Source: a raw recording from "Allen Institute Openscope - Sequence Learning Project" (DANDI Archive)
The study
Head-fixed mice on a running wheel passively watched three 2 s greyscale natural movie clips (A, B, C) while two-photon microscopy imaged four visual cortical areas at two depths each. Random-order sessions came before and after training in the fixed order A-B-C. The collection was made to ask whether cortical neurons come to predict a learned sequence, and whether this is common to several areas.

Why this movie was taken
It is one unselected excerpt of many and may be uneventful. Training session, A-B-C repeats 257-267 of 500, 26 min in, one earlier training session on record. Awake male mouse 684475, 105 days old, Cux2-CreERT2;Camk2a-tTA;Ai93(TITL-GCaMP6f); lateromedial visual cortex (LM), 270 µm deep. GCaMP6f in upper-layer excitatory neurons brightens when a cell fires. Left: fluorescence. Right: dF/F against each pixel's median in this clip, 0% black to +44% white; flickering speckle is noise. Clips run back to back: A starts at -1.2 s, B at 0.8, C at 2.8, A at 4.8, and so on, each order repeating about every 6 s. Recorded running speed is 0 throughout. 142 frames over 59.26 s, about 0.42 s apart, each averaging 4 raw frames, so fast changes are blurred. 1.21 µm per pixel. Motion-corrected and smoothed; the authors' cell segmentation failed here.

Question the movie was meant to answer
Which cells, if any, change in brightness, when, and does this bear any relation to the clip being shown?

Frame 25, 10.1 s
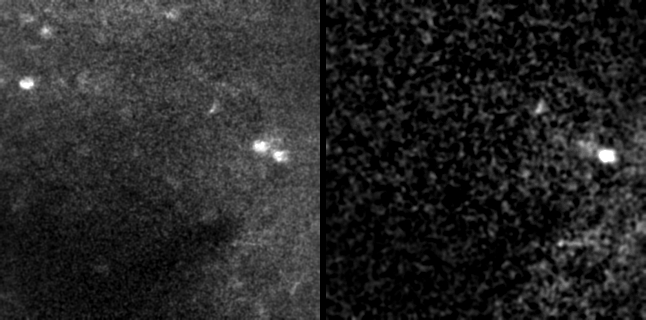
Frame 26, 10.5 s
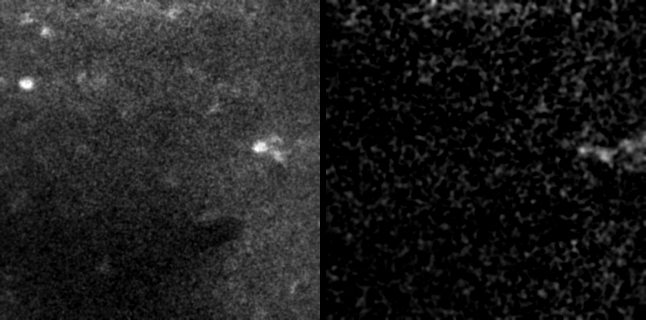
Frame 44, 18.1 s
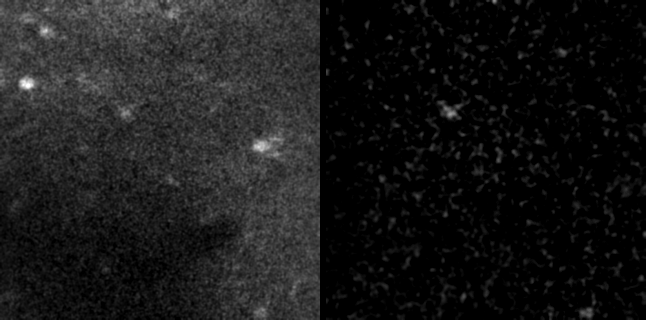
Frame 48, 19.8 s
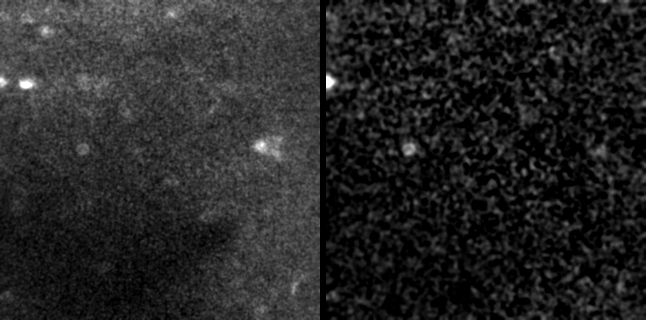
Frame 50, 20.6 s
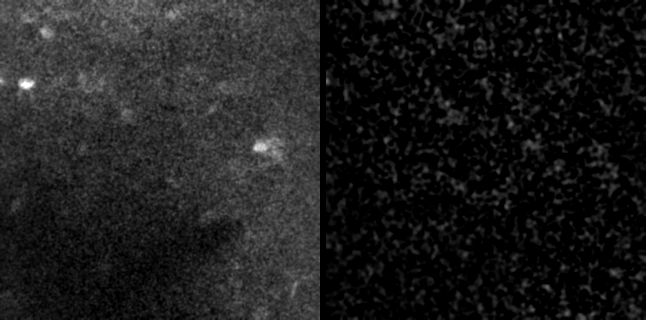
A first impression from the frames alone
One LM source repeatedly brightens late in clip B. Frames and notes: the source rises 1.4-1.9 s into B at 8.4, 38.7, 44.6, 50.4 and 56.7 s, and weakly at 14.3 s. That is six of ten B clips, with no clear rise elsewhere, and its rise precedes C. The bright body beside it stays steady, so motion is unlikely. Inference: it is driven by a late-B segment or anticipates C. The fixed order cannot separate these here. The random-order result cited in the summary favours B content.

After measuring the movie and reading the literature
One visual neuron marks one movie moment
A single neuron in a mouse's visual cortex brightens near the end of one of three film clips, on about half of its showings (14 of 27 over three recording days), and it did so three times when clips came in random order, so it more likely responds to what is on screen than to the next clip.

What remains untested comes first. The test that would separate a response to clip B from a learned expectation of C, this field in random order before training, could not be run. Neither the clip's pixels nor eye position were available. The claim is about one cell in one mouse.

The reader's observation holds. A small cell body in the upper left of this lateromedial field brightens near the end of six of ten B clips, 1.48-1.88 s after B begins, at 3.8 to 23.6 times the noise, and in none of twenty A and C clips in the same window. Two smaller rises outside appear only if the threshold is lowered. The true alignment beats all 141 circular shifts of the trace, and a search of the field without choosing cells ranks this spot first. Motion is 0.2 px or less and unrelated to the trace. Averaging blurs timing, but treats A, B and C alike and cannot create the locking.

In this movie B always precedes C, so it alone cannot separate content from expectation. Two other movies image the same field. Landmarks predict the cell's position, and an active source lies 2-3 px away in each, which chance would give in under 1%. Three days earlier, in fixed order, it rose weakly in the same window in five of ten B clips and no others. Four days later, in random order, it did so in three of seven B clips and none of 23 other presentations. Together that is 14 of 27 against 0 of 63.

The random-order hits came after B, B and C, and before B, C and C. Neither a preceding A nor a following C is needed. The support is thin, however: three hits, one of them before another B, none in the last three B clips, and one clear event 0.6 s into a C clip. The simplest account is a visual response to something late in clip B. A learned link in which B alone calls up C survives, but nothing requires it.

I found no evidence that late B drives the whole population: other clip windows matched it.

This is ordinary biology. The nearest paper opened, PMC8397750, shows V1 neurons firing in stochastic episodes at fixed movie moments, stable in timing over weeks while gain varies; PMC8397766 and PMC10619982 agree. The record reports no result and no dataset paper was found. What is added is small: one LM example, the same late-B timing in excerpts from three days, largely surviving shuffled clip order, in a plane where automatic segmentation failed.

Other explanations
1. Anticipation of C needing the A-B order: about 4%. Against: the three random-order hits came after B, B and C, none after A-B.
2. Learned B-to-C association set off by B alone: about 4%. Not tested. The deciding test, this field in random order before any training, is not among the movies; all three excerpts follow A-B-C exposure (earliest at repeat 216).
3. Reproducible eye or pupil change evoked by late B: about 4%. Not testable here.
4. 6 s rhythm or sequence phase: about 1%. Against: follows B in random order.
5. Motion, focus or neighbour bleed-through: about 1%. Against: checks. Slow axial shifts were not measured directly.
6. Chance pick among ~29 sources: under 1%. Against: the window fixed in the main movie and the registered position both held in two further movies.

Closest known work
Nearest: PMC8397750 (passages read): mouse V1 L2/3, repeated natural movies; sparse, temporally precise but stochastic episodes, stable in time and variable in gain across weeks. Same: phase-stable, unreliable episodes across days. Left as new: one cell in LM, and survival of shuffled clip order.
PMC8397766 (passages read): V1 natural-movie response events change amplitude across sessions. Differs in area and question.
PMC10619982 (passages read): movie-fields in 97% of LGN, V1 and AM-PM neurons, kept when immobile. Differs: another recording set, one long movie; LM not in the groups named.
PMC10849505 (passages read): trained ABCD sequences in V1 L2/3; no significant substitution error, raised activity at omitted stimuli. Bears on the anticipation rival; differs in stimuli and area.
PMC8967903 and PMC7018721: abstracts only, not opened.

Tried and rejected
- Motion, neighbour bleed-through, duplicated frames: rejected. Saturation affects only peak size.
- Label permutation assumes independent clips, so a circular-shift test was added; p weakens from 5e-5 to about 0.007 per movie, the floor for 142 shifts.
- Late B as a common driver: sources at 50% or better reliability in late B numbered 1, 0, 1, 3, 3, 1 in the six movies; other windows matched it in several, and A windows had more in the untrained movie (2 vs 1, all below the chance limit of 4). No population claim. At this threshold, under the all-source detection, the cell itself does not count in rec_16014940 (4/10) or rec_16015004 (3/7).
- Late-B source in an untrained AM mouse, 3/6 B and 0/24 others: picked after the fact from 82; not used.
- Second late-B source in random-order LM (306, 131), 5/7 and 0/23, stronger than this cell (4.18 vs 2.61): its mapped position lies outside the main field, so not followed; this cell is therefore not the most B-locked there.
- Day-to-day size change (peak dF/F 0.27, 0.93, 0.16) not read as learning: depth, baseline and clipping differ.

